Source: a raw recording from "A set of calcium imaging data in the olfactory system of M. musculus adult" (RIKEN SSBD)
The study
In vivo two-photon GCaMP imaging of the adult mouse olfactory system, from sensory neurons to mitral/tufted cells, comparing activity during nasal airflow (natural breathing, artificial sniffing or continuous flow) and during odors at several dilutions.

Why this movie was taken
It is one recording of many, not chosen for what it shows. It films the olfactory bulb, mitral/tufted cells (dendrites in glomeruli, inferred), with GCaMP (variant not recorded; brighter when calcium rises). Odor: 'Hex' (hexanoic acid or hexanal) 1:100, inferred from the label. Airflow is continuous instead of sniff pulses (inferred from 'Con'); the odor itself may be pulsed. The series also has periodic-airflow trials. Both panels show the same 509 x 24 µm strip, 0.66 µm per pixel, enlarged 3x. Top: gray fluorescence, lightly smoothed. Bottom: dF/F against the mean of 47-52 s, 4 µm blur: black no change, red +30%, yellow +80%, white +150% or more, blue -25%, cyan -50%. There are 207 frames, 0.106 s apart, each the mean of 3 scans, covering 47.0-68.8 s of a 76 s recording. Stimulus times are not recorded; odor onset at about 54 s is inferred from sampled trials of the series. There is no motion or bleaching correction and detector offset is not subtracted, so drift, focus shifts or bleaching can appear as dF/F change.

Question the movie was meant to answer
Does the calcium signal along the strip change around the inferred odor time under continuous airflow, and if so where, when and in which direction?

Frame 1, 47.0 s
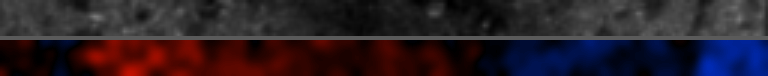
Mitral and tufted cells are the output neurons of the olfactory bulb, and this thin strip probably cuts through their dendritic tufts in several neighbouring glomeruli. In mouse, sensory axons carrying the same odorant receptor converge on a glomerulus and release glutamate onto these tufts, while periglomerular and granule interneurons inhibit the output cells. Depolarization and spiking let calcium in and brighten GCaMP; a fall below baseline can mean that ongoing firing has been suppressed. From other work, sensory neurons also respond to the mechanical force of airflow [PMC7378796], so these cells can be active without odor. Continuous flow removes the sniff rhythm, and the hexanoic acid or hexanal expected near 54 s tests what odor adds.

The cells are now in the pre-odor period, but the strip is not uniform. GCaMP sits about 5-15% above its 47-52 s mean across much of the long half, more in small patches, and about 13% below it in the territory at the opposite end. Neighbouring glomerular territories may therefore be at different phases of spontaneous or airflow-driven activity, though a small focus shift could also produce opposite changes. Dim patches in the resting fluorescence probably mark vessels or sparsely labelled neuropil; detector offset is not subtracted, so real fractional changes are larger than those given here, most of all in dim tissue. One frame cannot separate these explanations.

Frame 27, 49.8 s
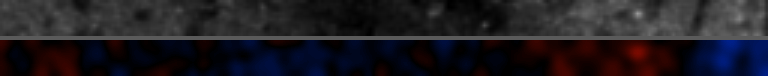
The mitral and tufted dendrites of the end territory fluctuate rhythmically before any odor. GCaMP there peaks about 26%, 20% and 18% above its mean at 47.4, 48.3 and 49.2 s and falls 11-14% below between, a cycle of about 0.9 s. The end-to-end difference at 47.0 s was therefore one phase of a fluctuation, not a lasting difference between glomeruli.

The long half tends to move the other way but far more weakly, by about 5%, and the far tip beyond it hardly moves. The amplitude changes sharply at the thin dark boundary of the end territory, and its strands keep their pattern as they brighten and dim. Ongoing activity in one glomerulus, from intrinsic bursting or steady airflow acting on its sensory axons, would fit; external tufted cells burst rhythmically in slices [PMC5776129]. Breathing is a less natural cause, since anesthetized rodents usually breathe at 2-4 Hz [PMC7378796], but depth movement cannot be excluded without a second fluorophore.

The neighbouring territory mostly follows the end territory more weakly, yet at 49.8 s it is slightly above its mean while the end territory is about 8% below, so the two are not rigidly coupled. Any odor response must outlast or exceed these swings.

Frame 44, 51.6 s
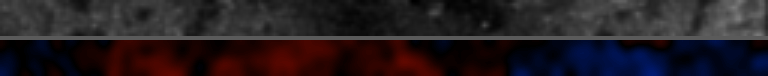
The mitral and tufted dendrites are still fluctuating around their pre-odor level, with no lasting rise or fall, and the swings are now smaller. GCaMP in the end territory climbs to about 11% above its mean at 50.1 s, drops to about 17% below by 50.5 s, rises to about 9% above at 50.9 s, then stays within about 5% of its mean. The long half does the reverse more weakly, from 6-8% below to about 6% above.

The drop of nearly 30% within 0.4 s is within reach of these dendrites and their GCaMP: in periodic-airflow trials of this series, the same end territory swings at least as far within each 0.6 s sniff. The speed is therefore no argument for tissue movement. The swings belong to whole territories and keep each territory's pattern of strands and gaps, which fits synchronous dendritic calcium, although uniform dimming by a small depth change could look similar. The opposition between the ends could reflect lateral inhibition, or two groups of glomeruli with different timing; nothing here separates these.

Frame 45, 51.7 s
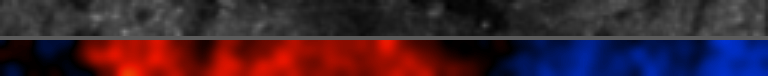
The mitral and tufted dendrites of the long half brighten together in one brief event. Within one frame, GCaMP along roughly 215 µm of that half goes from about 5% to about 20% above its mean, while the end territory falls to about 16% below and the neighbour to about 10% below.

Mouse glomeruli have a median diameter of about 78 µm [PMC12686850], so roughly three would have to fire together. Shared input or lateral excitation could do this, and the far tip, just beyond a dark border, does not join in at all. The fine pattern of the long half is no different from other moments, so a brief shared burst is at least as likely as a change of depth; small bright points and the dark round profile, perhaps an unlabelled cell body or a vessel, stand out more simply because the neuropil around them is brighter. The simultaneous fall elsewhere could be lateral inhibition, or the end territory's own cycle turning down.

This precedes the inferred odor onset by more than 2 s, so a brief 20% rise in part of the strip cannot by itself count as an odor response.

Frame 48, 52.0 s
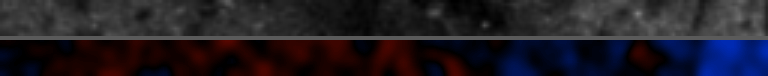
The mitral and tufted dendrites of the long half lose their brief elevation almost as quickly as they gained it. GCaMP there holds near 18-20% above its mean until 51.8 s, halves by 51.9 s and is about 3% above by 52.0 s, across several glomeruli's width at once. A loss of calcium at this pace suits a short shared burst reported by a fast GCaMP variant, and the fine bright points fade with the neuropil because both lose signal. A brief depth change remains possible, but nothing in the pattern requires one.

The two ends are not a simple seesaw. The end territory reaches its lowest level, about 24% below its mean, at 51.9 s, when the long half is already falling, and is still about 13% below at 52.0 s. Slower local suppression, or an independent rhythm in that glomerulus, would fit the lag.

In the neighbouring territory, a small point with thin strands stands out, probably a dendrite whose calcium falls less than that of its surroundings. No lasting response has begun.

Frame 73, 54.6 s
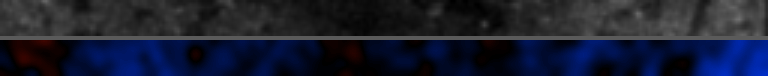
The mitral and tufted dendrites show no odor-driven rise as the inferred onset near 54 s passes; the slow rhythm of the end territory continues. GCaMP there peaks about 35% above its mean at 52.3 s, 30% above at 53.1 s and 20% above at 54.1 s, and falls about 15% below between, still roughly one cycle per 0.9 s. The long half moves the opposite way by only 5-10%, and the far tip by about 6%.

Throughout these swings the end territory keeps one pattern of strands and gaps, which simply brightens and dims, and shows almost no sideways shift. Rhythmic activity within that glomerulus is therefore the better reading, with depth movement the alternative.

At 54.6 s most of the strip lies slightly below its mean, about 14% in the end territory and 1-9% elsewhere, with only the far tip at baseline. The end territory is simply in the low phase of its cycle, and the small decrease elsewhere is within earlier swings, so it is no evidence of odor-driven inhibition.

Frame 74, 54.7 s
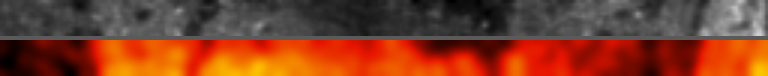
The mitral and tufted dendrites show the first odor response: within one frame, about 0.7 s after the inferred onset, GCaMP goes from slightly below its mean to about 30-50% above it across the long half and about 46% above it in the end territory. Both rise together, unlike their usual opposition. The small decrease at 54.6 s did not persist, so it gives no support for odor-driven inhibition.

The rise is uneven. The far tip of the long half, about 60 µm wide, is only about 7% above baseline behind a fairly sharp border, and in the neighbouring territory the rise weakens from about 33% next to the dark gap to 15% near the end territory. Glomeruli whose sensory axons are excited a little later, or more weakly, would produce this.

Dark round profiles and dark boundaries, perhaps cell bodies and vessels, stand out more as the labelled dendrites around them brighten, but they keep their places, so tissue movement need not contribute. Persistence would confirm calcium.

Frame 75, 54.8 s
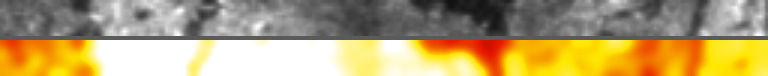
The mitral and tufted dendrites are now in a strong odor response. In one more frame, GCaMP passes 150% above its mean along roughly 140 µm of the long half, with nearly 190% at its strongest, several times any pre-odor swing, while the end territory reaches about 86%. Odor-driven sensory axons probably release glutamate onto many tufts nearly together, and the resulting depolarization and spikes let calcium in. The dendrites keep their positions and pattern, so a focus shift does not explain it.

The far tip was only late: it climbs from about 7% to about 63%, less than a tenth of a second behind the rest. Its sharp border persists, fitting a separate glomerulus with weaker or slightly slower input. The neighbouring territory reaches 60-80%, still least near the end territory. The least responsive patch, about 30%, overlies dark, probably unlabelled tissue or a vessel, where uncorrected detector offset shrinks dF/F, so it need not mean inhibition.

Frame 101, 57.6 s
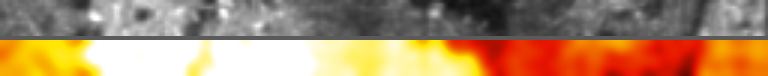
The mitral and tufted dendrites are driven in a regular train, one calcium rise about every 0.6 s. GCaMP across the long half peaks at 55.0, 55.6, 56.2, 56.7 and 57.4 s, near 190-200% above its mean, and sinks between peaks to about 150% at first and 110% later. The far tip and the neighbouring territory rise and fall with it. At 57.6 s the strip is only on the way down from one of these peaks. The interval matches the 0.6 s artificial sniffs of the series, so odor probably reaches the nose in pulses even though airflow is labelled continuous. Each pulse excites the sensory axons, and calcium partly clears before the next.

The end territory keeps the same beat about half a cycle late, peaking at 55.4, 55.9, 56.5 and 57.0 s while the others are lowest. Delayed firing after inhibition, or slower sensory input, could place it there; in other work, tufted and mitral cells prefer different sniff phases [PMC7378796]. Its slow 0.9 s pre-odor rhythm has vanished, which breathing movement should not have done.

The first pulse is special. The part of the neighbour next to the end territory reaches about 140% at 55.0 s but only about 60% on the next pulse, and the end territory's peaks fall from about 105% to 67%. The far tip also peaks first, at about 120%. Adaptation of sensory neurons or recruited inhibition would fit.

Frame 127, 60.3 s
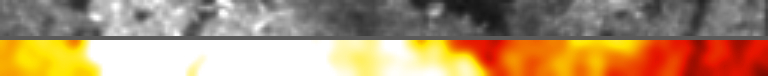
The mitral and tufted dendrites keep following the 0.6 s drive, with peaks at 58.0, 58.6, 59.2, 59.8 and 60.3 s. GCaMP in the long half reaches about 184% above its mean on the first of these and 170% on the last, with troughs between of about 90-110%. The response is therefore a train of bursts riding on incompletely cleared calcium, and it tires only slowly. Steady sensory adaptation or growing interneuron inhibition could explain the decline.

The neighbouring territory follows each pulse more completely, from about 55-60% at the peaks to 12-24% in the troughs, so its calcium nearly clears every time. The far tip swings between about 55-60% and 85-105%. At 60.3 s all three are at or near a peak.

The end territory still fires half a cycle out of step, peaking at 58.3, 59.0, 59.5 and 60.1 s, and its peaks decline from about 58% to 46%. It is low now, near 29%, because the others are high, not because its response has ended. This regular alternation, at the stimulus-like interval, is better explained by glomeruli responding at different phases of each odor pulse than by tissue movement.

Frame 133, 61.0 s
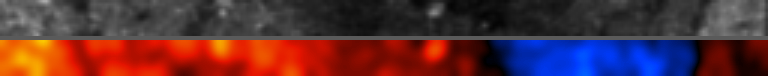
The mitral and tufted dendrites of the long half are losing their odor response because the next 0.6 s pulse does not come. GCaMP there falls from about 170% above its mean at 60.4 s to 104% at 60.6 s, 69% at 60.8 s and 26% at 61.0 s, when the next peak was due. That made ten rises over about 6 s. The fall is smooth, with a time constant of roughly 0.2-0.3 s, and bright points and dark round profiles stay in place while the neuropil around them dims, so calcium is probably being cleared after sensory drive stops.

Each territory ends in its own phase. The end territory makes one more rise, to about 43% at 60.6 s, half a cycle after the last peak elsewhere, then sinks to about 10%. The far tip dips to about 42% and rises again to 51%, so its dendrites receive or generate one last late excitation after the long half has stopped.

The neighbouring territory falls from about 53% to about 20% below its mean, already deeper than any of its pre-odor lows. Post-odor inhibition of its ongoing firing, or reduced sensory drive, would fit.

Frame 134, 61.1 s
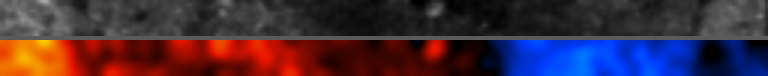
The mitral and tufted dendrites of the long half have now lost nearly all of their odor response, with no rebound. GCaMP there falls from about 26% to about 15% above its mean. This continues the same smooth decline, each frame keeping roughly 60% of what was left, as expected when calcium clears without new input; no extra movement is needed to explain it.

The far tip stays at about 52%, and its border with the dimming long half is now sharp again. A separate glomerulus with delayed input or prolonged local excitation is plausible, since it has just risen again rather than simply decaying slowly.

The end territory drops from about 10% above its mean to about 6% below, still within its pre-odor range. The neighbour is different: at 22-29% below, it is about twice as far down as in any pre-odor swing, so suppression below its ongoing level has probably begun there. Only a lasting decrease would show that it is more than the end of a cycle.

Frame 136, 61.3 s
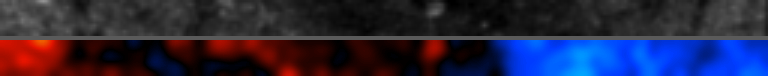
The mitral and tufted dendrites of the long half have returned to about their pre-odor level: GCaMP there goes from about 15% above its mean to within about 8% of it, with small patches slightly below. The far tip follows late, falling from 52% to about 21% in 0.2 s. Once it starts, its fall is only a little slower than that of the long half, so late excitation explains its lag better than slow clearance.

A compact bright profile beside the dark gap still holds about 20-30% while the neuropil around it reaches baseline. It may be a tufted cell body or thick dendrite, which would clear calcium more slowly than fine tufts.

The end territory drops from slightly below to about 23% below its mean, close to its deepest pre-odor low. The neighbour reaches about 25-35% below, clearly deeper than it ever went before odor. Every region is now falling or low, without the usual opposition. That suits calcium loss with some post-odor suppression, strongest in the neighbour, although a shared depth shift remains possible.

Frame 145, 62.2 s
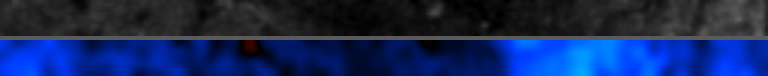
The mitral and tufted dendrites of the far tip and the neighbouring territory now slide or stay well below their pre-odor level, so the odor response has probably given way to suppression there. The far tip loses its remaining 21% by 61.5 s, then sinks more slowly to about 23% below its mean. The rest of the long half follows gradually and less, to about 7-15% below.

The core of the neighbouring territory stays about 35% below for nearly a second and its edges about 25% below, with an almost unchanged pattern, whereas its pre-odor lows were shallower and soon reversed. The end territory reaches about 28% below at 61.4 s, recovers to about 12% below by 61.8 s, then dips again to about 24% below.

The compact bright profile fades to near baseline but stays in place, as do the small bright point and dark boundaries, so focus explains little of this decline. Lingering granule or periglomerular inhibition, or adapted sensory neurons, could lower ongoing firing; in other work, glomeruli excited by an odor are often suppressed for seconds afterwards [PMC13066794]. Slow drift or bleaching could contribute only if it acted on some territories and not others.

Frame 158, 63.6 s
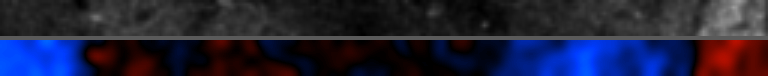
The mitral and tufted dendrites now differ by territory. GCaMP stays about 25% below its mean in the far tip, while the neighbouring territory remains low but eases, its core from about 35% to 22% below and its edges from about 25% to 13% below. The sharp borders and the steady bright point in the neighbour fit lasting, glomerulus-specific inhibition, or less sensory drive after odor. A slow local depth change is still possible.

The long half wavers with a smaller amplitude, near its mean at 62.8 s, about 12% below at 63.2 s, and back at its mean with patches slightly above at 63.6 s. Uniform bleaching would not leave it there while its neighbours stay low.

The end territory swings again: from about 24% below to about 2% above by 62.7 s, back to 18% below at 63.1 s, then to nearly 20% above at 63.5 s. These rises come about 0.85 s apart, like those before odor and unlike the 0.6 s odor train, so the ongoing rhythm of this glomerulus is returning; a second odor response would have the faster beat.

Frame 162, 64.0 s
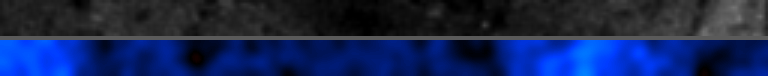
The mitral and tufted dendrites are in the low phase of the returning slow rhythm. GCaMP in the end territory falls from about 15% above its mean to about 6% below by 63.8 s, then levels off. The long half follows over about 0.3 s, from near its mean to about 9% below almost throughout.

The neighbouring territory dips by about 5% with them, to 18-29% below, while the far tip barely changes, at about 26% below. That would fit a brief burst ending in glomeruli still able to fire, with little response in those still suppressed. A bright point beside the far tip's border fades as the surrounding signal drops, and the neighbour's own bright point stays, so no clear change of depth is needed.

The far tip has now stayed more than 20% below for about 2 s, and the neighbour's core for about 3 s, which strengthens the case for lasting local suppression there.

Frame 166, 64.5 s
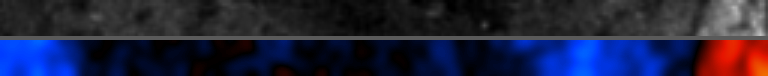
The mitral and tufted dendrites of the end territory probably fire another brief burst, while suppression persists elsewhere. GCaMP there drifts to roughly 13% below its mean by 64.2 s, then climbs in two frames to about 27% above, reaching 40% at its outer edge. The rise stops at the thin dark boundary, and its bright strands and dark gaps keep their places as they brighten. That fits calcium entering one glomerulus, though local tissue movement remains possible.

This comes about 1 s after the rise at 63.5 s, close to the spacing of rises at 52.3, 53.1 and 54.1 s, so the pre-odor rhythm is probably returning. In other work, external tufted cells burst rhythmically [PMC5776129].

The long half follows a frame later, only from about 10% below to near baseline, without the old opposition. The far tip and the core of the neighbouring territory stay about 24% below, further supporting lasting local suppression.

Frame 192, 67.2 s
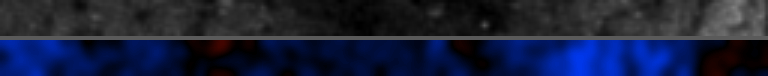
The mitral and tufted dendrites of the end territory keep their slow rhythm, roughly 0.75-1.05 s per cycle, while lower activity persists elsewhere. GCaMP there peaks about 30% above its mean at 64.6 and 65.3 s and 21% above at 66.3 s, falls to about 10-13% below between, and is only near baseline by 67.2 s, so the bursts are weakening.

The strands look softer in the low phases because their signal shrinks toward the constant background, but they keep the same places and the same pattern as before and during odor. An oblique process in the long half is easier to see in some frames, so a small depth component cannot be excluded. Variable bursting in one glomerulus, or fluctuating input to it, remains the more likely cause than regular breathing movement.

The long half reaches 5-10% above its mean, then falls to about 4% below by 67.2 s. It now tends to rise shortly after the end territory instead of opposing it.

The suppressed territories begin to recover. The far tip eases steadily from about 24% to 12% below. The core of the neighbour is still about 20-25% below in most frames and its edges 10-18% below, now for some 6 s, so post-odor suppression there is lasting but slowly lifting.

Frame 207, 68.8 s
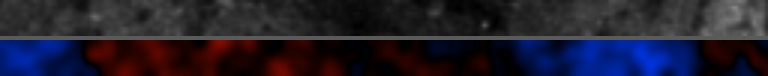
The mitral and tufted dendrites end the movie with the slow rhythm continuing and the post-odor suppression partly lifted. GCaMP in the end territory falls about 20% below its mean at 67.7 and 68.6 s, rising to about 12% above at 68.2 s and reaching its mean again at 68.8 s. Its strands dim in both lows without moving, so bursting or fluctuating input in that glomerulus remains likelier than breathing movement.

The long half rises only to about 3-5% above its mean at 67.5, 68.3 and 68.8 s and falls about 5% below between. It has recovered its pre-odor level, and nothing resembles the 0.6 s odor train.

The far tip stays about 11-15% below its mean, roughly half as low as at 64 s, so its recovery holds. The neighbour's core swings between about 12% and 27% below, shallower than the 35% seen just after odor, over 7 s after the response collapsed. Inhibition or sensory adaptation that wears off over several seconds would fit this return; bleaching would deepen it instead. A slow local depth change cannot be fully excluded.

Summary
Mitral and tufted cells receive glutamate from odor-sensing axons in glomeruli, while local interneurons restrain them; GCaMP reports the calcium that enters as they depolarize and fire. From 47 to 54.6 s, the end territory fluctuated between about 25% below and 35% above its mean, roughly every 0.9 s, while the long half mostly moved the other way by 5-10%, apart from one brief 20% rise at 51.7 s. The swings stayed within territories, with negligible sideways shift and an unchanged pattern, so ongoing glomerular activity is likelier than tissue movement. At 54.7-54.8 s, GCaMP rose across nearly the whole strip, to about 200% by 55.0 s in the long half and roughly 90-140% elsewhere. The response was then a train of ten rises about 0.6 s apart, the long half moving between roughly 100% and 200%. The far tip and neighbour kept the same beat, the end territory about half a cycle late. After 60.4 s the next rise failed and the long half fell smoothly to baseline by 61.3 s; the far tip rose once more, then followed by 61.5 s. The far tip then sank about 27% below its mean and the neighbour 25-37% below, both recovering partly by 68.8 s, while the long half returned near baseline and the end territory resumed its slow rhythm.

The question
Yes. Calcium increases along nearly the whole strip about 0.7 s after the inferred onset, most strongly in the long half; frames at 54.6, 54.7 and 54.8 s show the transition. The rise lasts about 6 s and is pulsed: the 0.6 s interval equals the artificial sniff interval of this series, so odor was probably delivered in pulses although airflow is labelled continuous. Frames at 60.3-61.3 s show the collapse. A decrease follows, clear at 62.2 and 63.6 s in the far tip and neighbour. A second continuous-airflow trial shows the same rise, 0.6 s train, late far tip and slow post-odor decrease. In the two periodic-airflow trials the strip already oscillates every 0.6 s before odor, whereas here it does not; continuous airflow thus removes the sniff-locked baseline rhythm, while the odor train remains. Without recorded odor times, true latency and offset remain unknown, and without detector-offset correction the percentages understate changes in dim tissue.

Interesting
1. Glomeruli out of phase: the end territory peaks about 0.3 s after the others on every odor pulse. In the periodic trials it peaks close to the others without odor and shifts by about half a cycle during odor. Delayed excitation after inhibition, or late-firing mitral cells, could explain this. Confidence in the timing is high, in its cause low. Test with sensory-axon imaging, GABA receptor blockade and several odors.

2. Post-odor decrease: the far tip and neighbour stay low for seconds and recover slowly, while the long half does not. Other work finds that glomeruli excited by odor are often suppressed for seconds afterwards [PMC13066794]. Confidence in reduced activity is moderate to fairly high, because it repeats between trials; inhibition and sensory adaptation remain unseparated. Test with a calcium-independent fluorophore and sensory-axon imaging.

3. A slow rhythm of about 0.9 s in the end territory, before and after odor but absent during it, and much weaker before odor in the repeat trial. That variability, and its disappearance while the odor train runs, argue for rhythmic bursting or fluctuating input over breathing movement. Confidence is moderate. Test by recording respiration with dual-colour imaging, or by electrical recording.

